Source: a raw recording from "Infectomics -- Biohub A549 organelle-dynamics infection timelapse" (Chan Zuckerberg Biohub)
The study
Live human A549 lung adenocarcinoma cells carrying fluorescent reporters are imaged in 3D over time by light-sheet fluorescence and label-free microscopy, to follow organelles with and without virus. With this marker there are 30 Zika fields (MOI 5, five wells) and 6 uninfected control fields (one well). Fields of one well can overlap, so they are not independent replicates.

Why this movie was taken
It is one Zika field (MOI 5) of this systematic collection, not chosen for what it shows. Left panel: green = TOMM20 (mitochondria), magenta = pAL17 (viral infection reporter). From general knowledge, not the record, flavivirus sensors of this kind are anchored in the endoplasmic reticulum and move into the nucleus once the viral protease cuts them. Right panel: label-free phase of the same field, one plane. 61 frames, 30 min apart, from 5 to 35 h after infection (archive's hours post perturbation taken as the first frame); 0.227 µm per pixel. Fluorescence is a projection that may not span the full cell depth, shown at gamma 0.7 with fixed contrast; the brightest parts can saturate. Bleaching, drift and focus are uncorrected.

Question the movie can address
Do reporter signal and location, mitochondria, and cell shape or number change over time in this Zika-exposed field, and if so when and in which cells?

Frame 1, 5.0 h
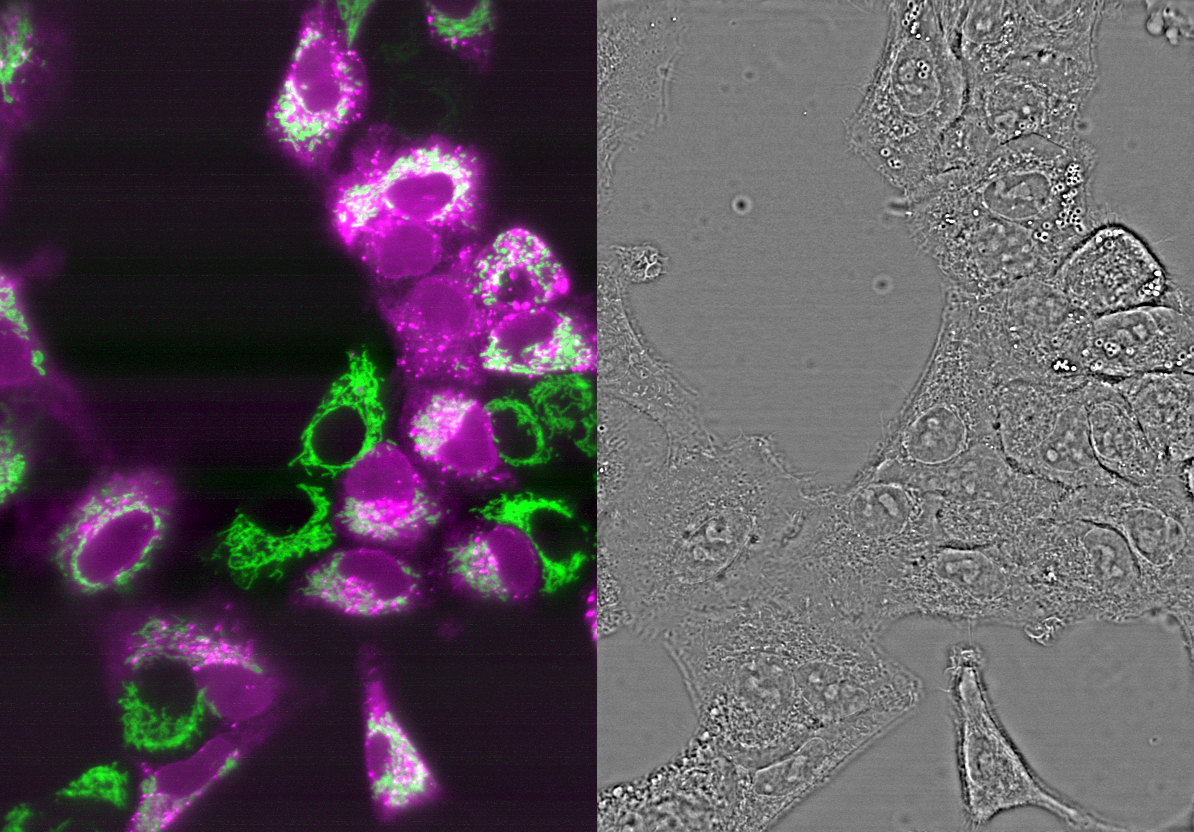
A549 cells, a lung epithelial tumour line, grow here as a spread patch with open edges, and most are flat, attached and have clear nuclei with nucleoli. TOMM20, part of the outer-membrane import complex, marks mitochondria that make ATP and host antiviral signalling through MAVS. Zika enters by endocytosis, translates its genome on the endoplasmic reticulum and remodels that membrane into replication sites. Its NS2B-NS3 protease should cut pAL17, sending the reporter to the nucleus, so the movie can ask when each cell shows protease activity and what its mitochondria and shape do then.

At 5 h the population is mixed. Several cells have TOMM20 but almost no pAL17; their mitochondria form long, branched networks around a dark nucleus, and their infection cannot be read from this reporter. Cells expressing pAL17 hold it in perinuclear membranes and scattered puncta, yet many also have a diffuse nuclear signal, in some rivalling the cytoplasm. This early it is probably baseline leakage or out-of-plane signal, though early cleavage cannot be excluded; a further rise within the same nucleus would be more telling. One compact, granular cell at the patch's outer side, and vesicle-filled neighbours, suggest some stress or variation already, not necessarily viral.

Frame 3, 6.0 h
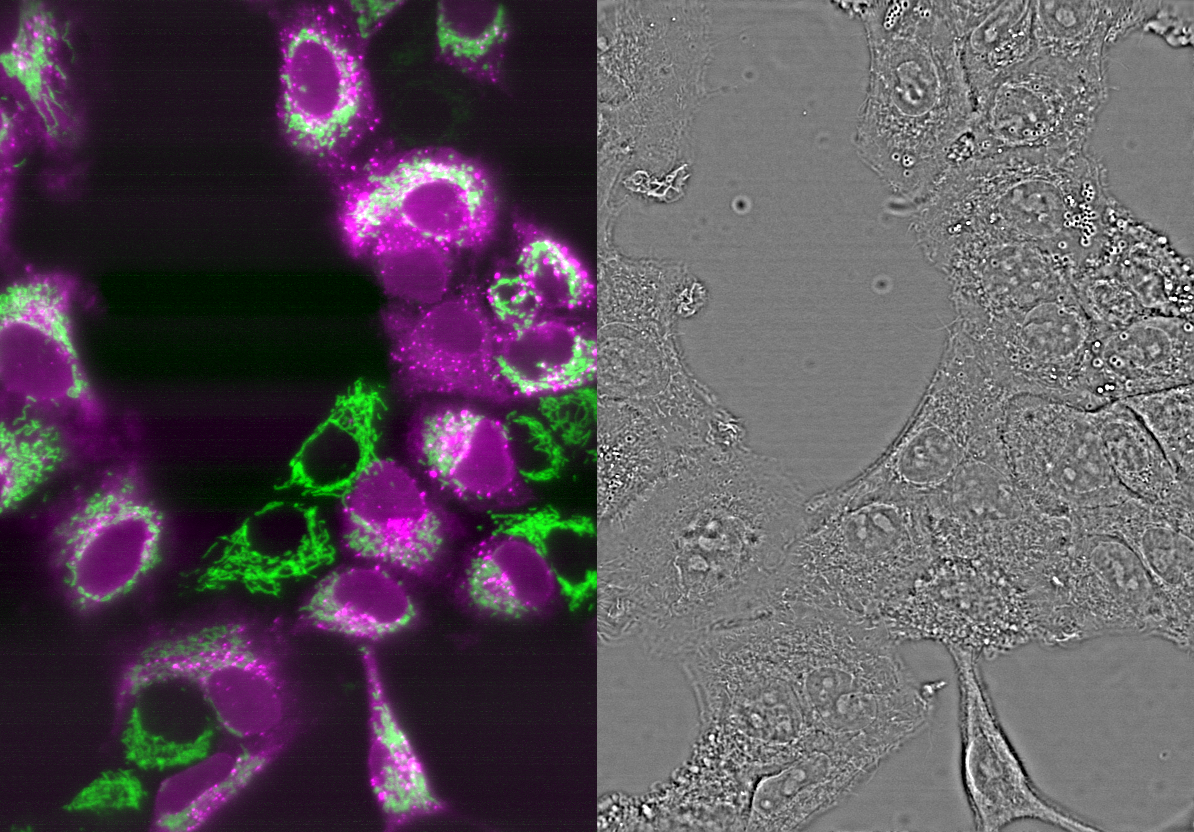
The compact cell on the patch's outer side is probably finishing division. Its single rounded body becomes two adjoining bodies by 5.5 h, and by 6.0 h both have flattened against their neighbours. TOMM20 is scattered as short fragments at first, then gathers into curved, more connected arrays around two dark centres. Mitochondria generally fragment for partition in mitosis and refuse afterwards, so the earlier suggestion of stress should give way to late mitosis. The daughters' centres hold little pAL17, so there is no sign of cleaved reporter there.

The isolated spindle-shaped cell extends its process to the patch edge and stretches thinner, consistent with active migration and contact. A cell at that edge turns densely granular in phase and hides its nucleus, yet keeps its perinuclear mitochondria; it is probably thickening or ruffling.

Elsewhere nuclear pAL17 shows no sustained rise, and TOMM20-only cells keep branched networks, so protease activity remains undemonstrated.

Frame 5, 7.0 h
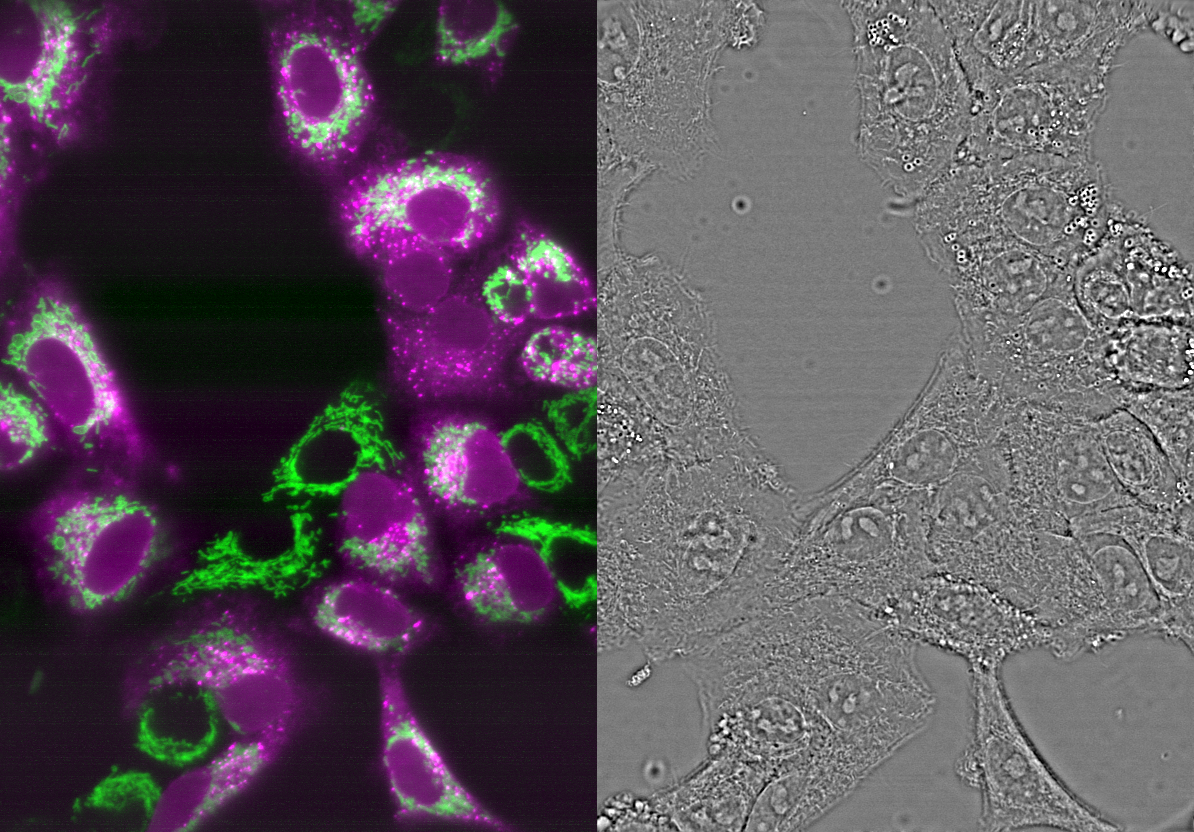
The cells are mainly migrating and changing shape, with no sign yet of a protease response. Along the open gap, the elongated pAL17-positive cell shifts inward and sends a tapered process toward its neighbour, while its mitochondria stretch alongside the nucleus; some look ring-like or looped. The spindle-shaped cell keeps its contact with the patch and broadens around a now clear nucleus. Its contact partner loses the granules over its nucleus by 6.5 h, then regains them mostly at its margin, supporting reversible ruffling or thickening.

Among the vesicle-filled cells, one compacts by 7.0 h: its phase boundary sharpens and TOMM20 clusters across a smaller body. This could be mitotic rounding or contraction from stress; no chromosomes are resolved. A TOMM20-only cell lower in the patch also draws its mitochondria into a tight perinuclear ring.

Nuclear pAL17 remains roughly steady within trackable cells, favouring baseline signal over accumulating cleavage.

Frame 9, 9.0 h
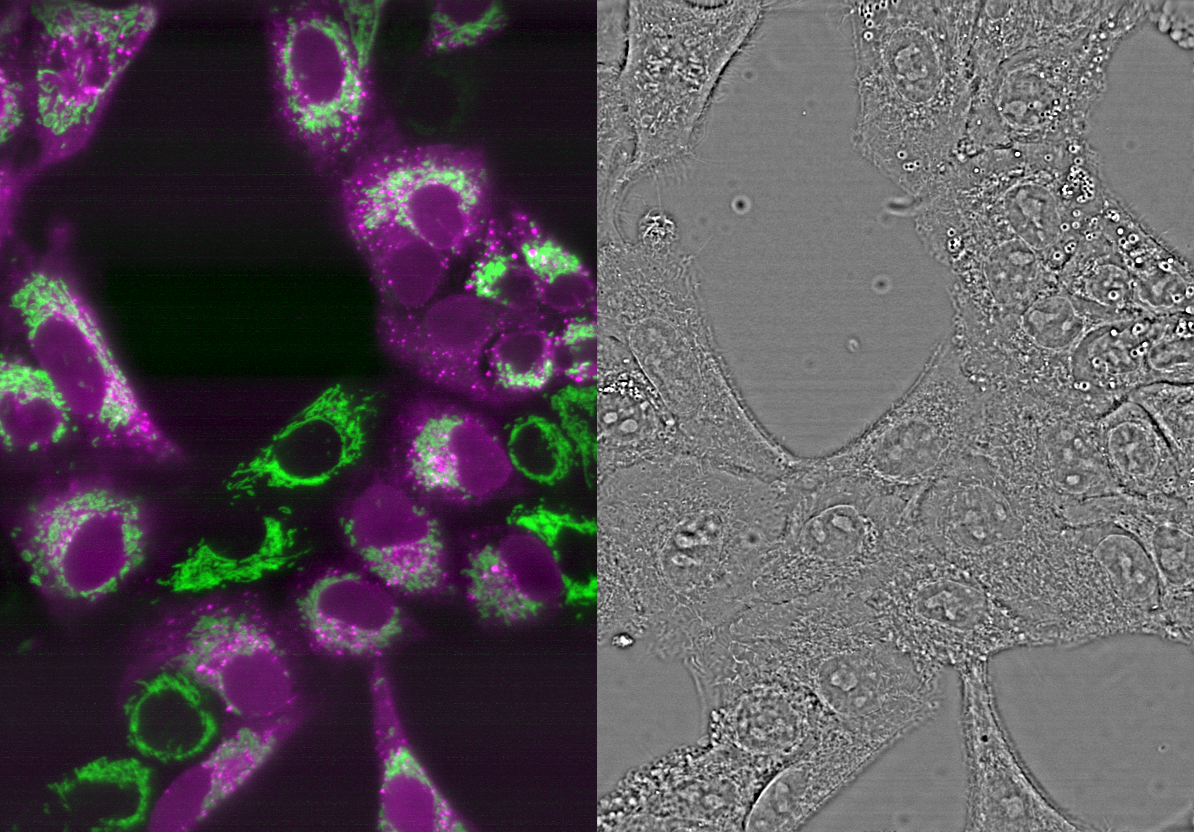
The control of the cell cycle, not a protease response, dominates this interval. The vesicle-filled cell that compacted at 7.0 h was rounding for mitosis rather than contracting from stress: by 7.5 h it has become two small bodies, each with its own TOMM20 ring, and by 9.0 h both daughters have flattened around phase-clear nuclei. The daughters of the earlier division also spread, so cells still divide after exposure.

The cell at the top of the open gap probably enters mitosis next. It has an intact nucleus at 8.5 h, but by 9.0 h that outline is gone, its edges have pulled in and mitochondria and pAL17 puncta lie across the former nuclear area. Nuclear envelope breakdown would explain this; a folded or thickened cell could look similar.

The edge cell again loses most of its granules by 7.5 h, then partly regains them, fitting reversible ruffling. TOMM20-only cells keep branched or ring-shaped arrays. In trackable interphase cells nuclear pAL17 does not rise, so protease activity is still unshown.

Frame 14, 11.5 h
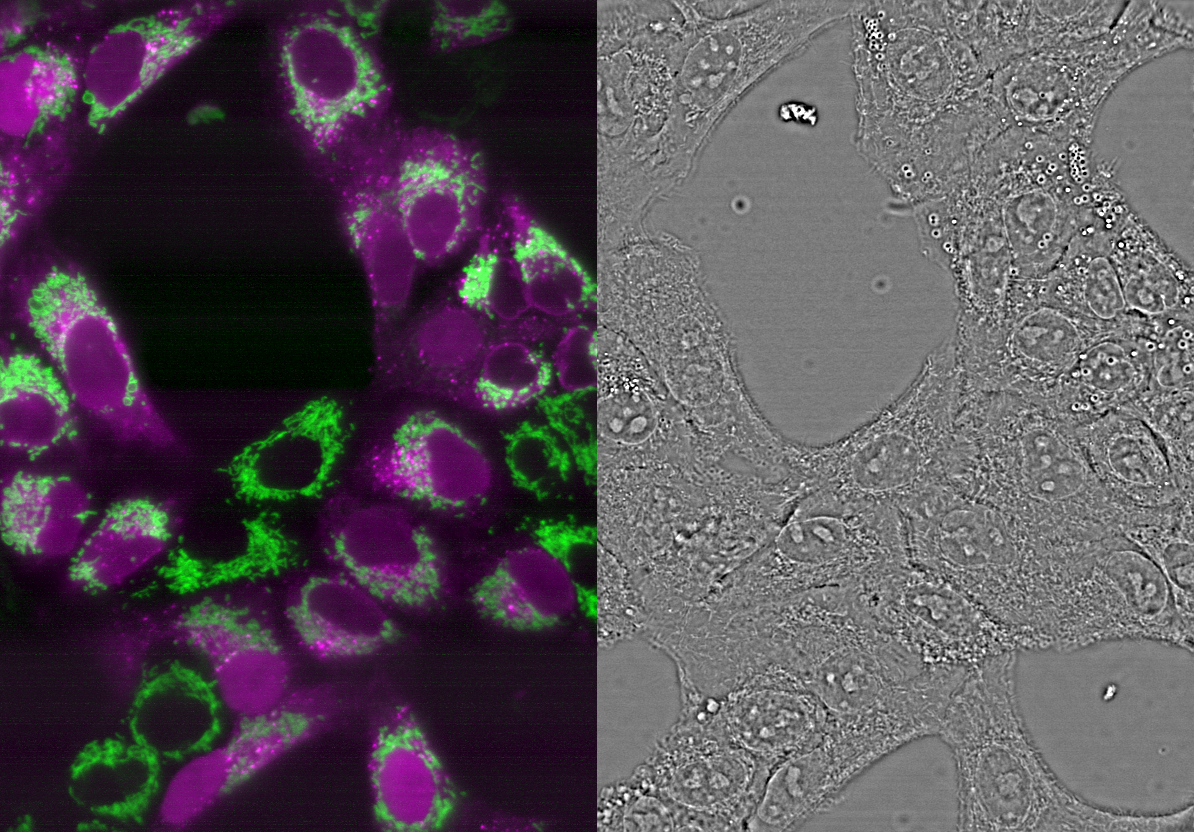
Some cells now begin to move pAL17 into their nuclei, while others still divide. In the spindle-shaped cell the nuclear signal rises by nearly a third from 9.0 to 11.0 h as the perinuclear signal falls by about a third, so the nucleus goes from slightly dimmer than its surroundings to almost twice as bright. Thickening on shortening would brighten both compartments; this opposite change fits release of the reporter from membranes, as protease cleavage would cause. The flat cell at the bottom edge gains about 40% in its nucleus from 9.5 h, and a cell with a strikingly bright nucleus enters at the upper-left edge by 11.0 h, its earlier history unseen.

The cell at the top of the open gap was indeed in mitosis: at 9.5 h two bodies are pinched apart with a narrow bridge, and by 10.0 h a clear nucleus with nucleoli is back. The large flat cell left of the TOMM20-only pair still excludes mitochondria from its nucleus at 10.0 h, though its nucleoli have faded in phase. By 10.5 h it is two rounded bodies with short, scattered mitochondria, and by 11.5 h both daughters have flattened around new nuclei.

Those daughter nuclei regain pAL17 within about an hour. Mitosis probably returned a diffusible pool to the nucleus, so this need not mean new cleavage. TOMM20-only cells keep branched networks.

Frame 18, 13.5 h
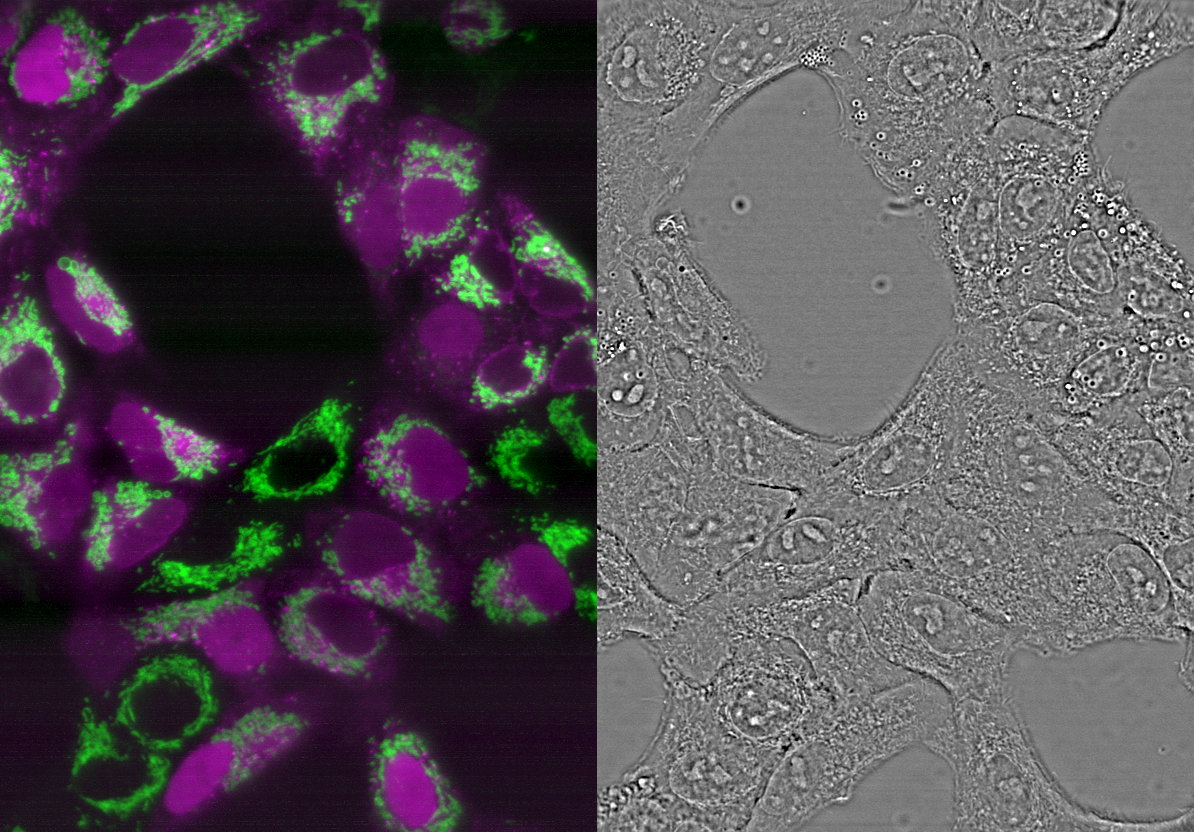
The elongated pAL17-positive cell beside the open gap goes through mitosis in about an hour, while other cells keep loading their nuclei with reporter, so cells exposed to virus can still cycle. The dividing cell has an intact nucleus at 11.5 h. By 12.0 h it has pulled in to a refractile, lens-shaped body held by thin fibres, with a dark central patch that is probably condensed chromosomes excluding the reporter. Two bodies joined by a narrow bridge follow at 12.5 h, and by 13.0 h both daughters have flattened.

Both daughter nuclei hold diffuse pAL17 by 13.0 h, within 30 min of separation. That strengthens the idea that a soluble pool simply re-enters new nuclei, though it cannot tell whether that pool was cleaved. The mother's ring-shaped mitochondria persist through division and end up mainly in the upper daughter, so they are not just a rounding effect; their cause is unknown.

Nuclear accumulation without division is the better protease evidence. The spindle-shaped cell's nucleus stays bright while its cytoplasm fades, so it now stands at more than twice its surroundings. The flat cell just above the lower TOMM20-only pair shows the same shift, its nucleus brightening until 13.0 h and standing clearly above the cytoplasm. The upper-left corner cell's nucleus also gains on its cytoplasm. TOMM20-only cells keep their networks.

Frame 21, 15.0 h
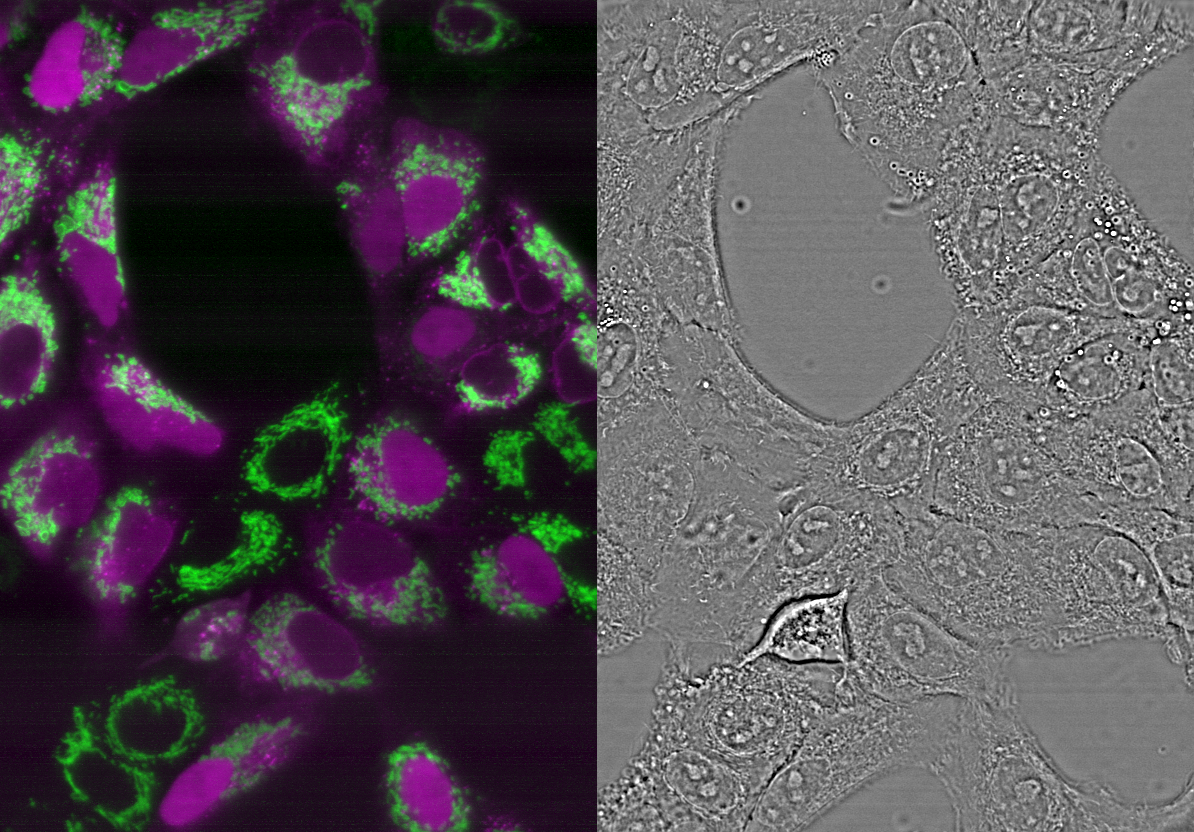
The first clear cell death in this field begins, and it strikes a cell whose reporter had already moved to the nucleus. A flat pAL17-positive cell just above the lower TOMM20-only pair blebs violently by 14.0 h, pulls into a smaller blebbing body with one large bleb by 14.5 h, and by 15.0 h is a shrunken, angular, refractile remnant held by thin points. This looks like apoptosis, in which actomyosin contraction drives blebbing, and no daughters form. Its pAL17 nucleus is still distinct at 14.0 h; the signal is then patchy and TOMM20 faint, fitting collapse of compartments, though thickness and focus contribute. While the cell was still flat, its nuclear pAL17 had climbed by about 40% between 9.0 and 13.0 h, so a Zika-driven death is plausible, though no viral protein is seen.

The cell just right of the central TOMM20-only pair now follows: its round nucleus brightens by about two thirds from 13.0 to 15.0 h while the cell stays flat, without division, and passes its cytoplasm in brightness. The upper-left corner cell also stays strongly nuclear.

Elsewhere the gap-side daughters spread along the free edge, and the upper one keeps its ring-shaped mitochondria. Two adjoining vesicle-rich cells show pAL17 at nuclear rims around dark interiors, as expected for uncleaved reporter in the nuclear envelope.

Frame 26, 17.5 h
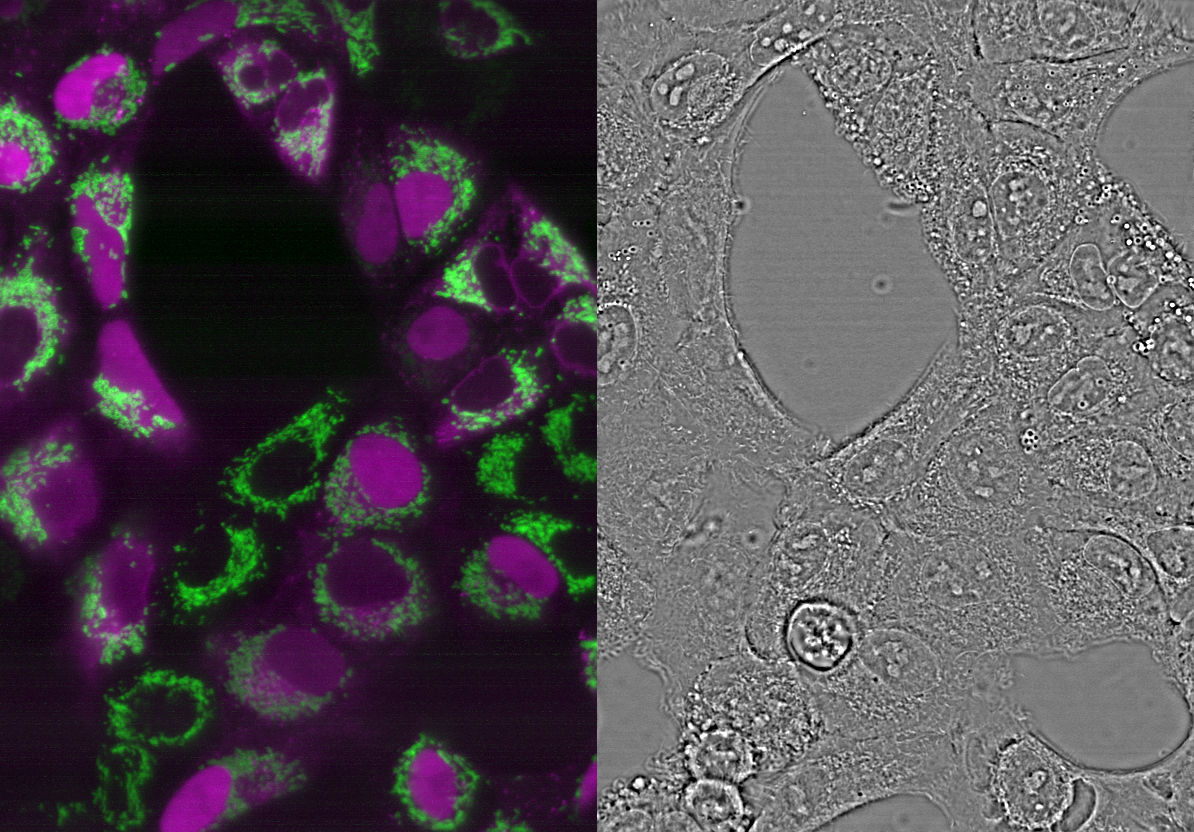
Nuclear entry of pAL17 now spreads through flat, undivided cells, alongside further divisions. The nucleus just right of the central TOMM20-only pair reaches almost three times its cytoplasm by 17.0 h. The round nucleus right of the gap, dimmer than its cytoplasm until 13 h, exceeds it about twofold by 17.0 h, and a cell farther to the right also brightens. Their cytoplasmic signal falls meanwhile, as expected if protease releases the membrane-held reporter; mitosis cannot explain it.

The cell at the upper end of the open gap loses its nuclear outline around 16.5 h, rounds up on retraction fibres by 17.0 h, and by 17.5 h has flattened with mitochondria around two new nuclei. Both stay nearly free of pAL17, as the mother's was, unlike those of the gap-side daughters. Mitotic mixing alone therefore does not fill nuclei; cells differ in how much soluble reporter they hold, probably because cleavage has begun in only some. The lower TOMM20-only cell of the bottom pair also appears to divide, becoming two abutting round bodies by 17.5 h.

The dying cell rounds into a smooth refractile sphere while its pAL17 and TOMM20 vanish from the projection by 16.0 h, through leakage or lifting out of the sampled depth.

At the left margin a cell retracts and blebs by 16.5 h, then a strongly pAL17-positive nucleus appears there by 17.5 h; division partly outside the field is possible. The lower gap-side daughter shifts its mitochondria to the opposite side of its nucleus.

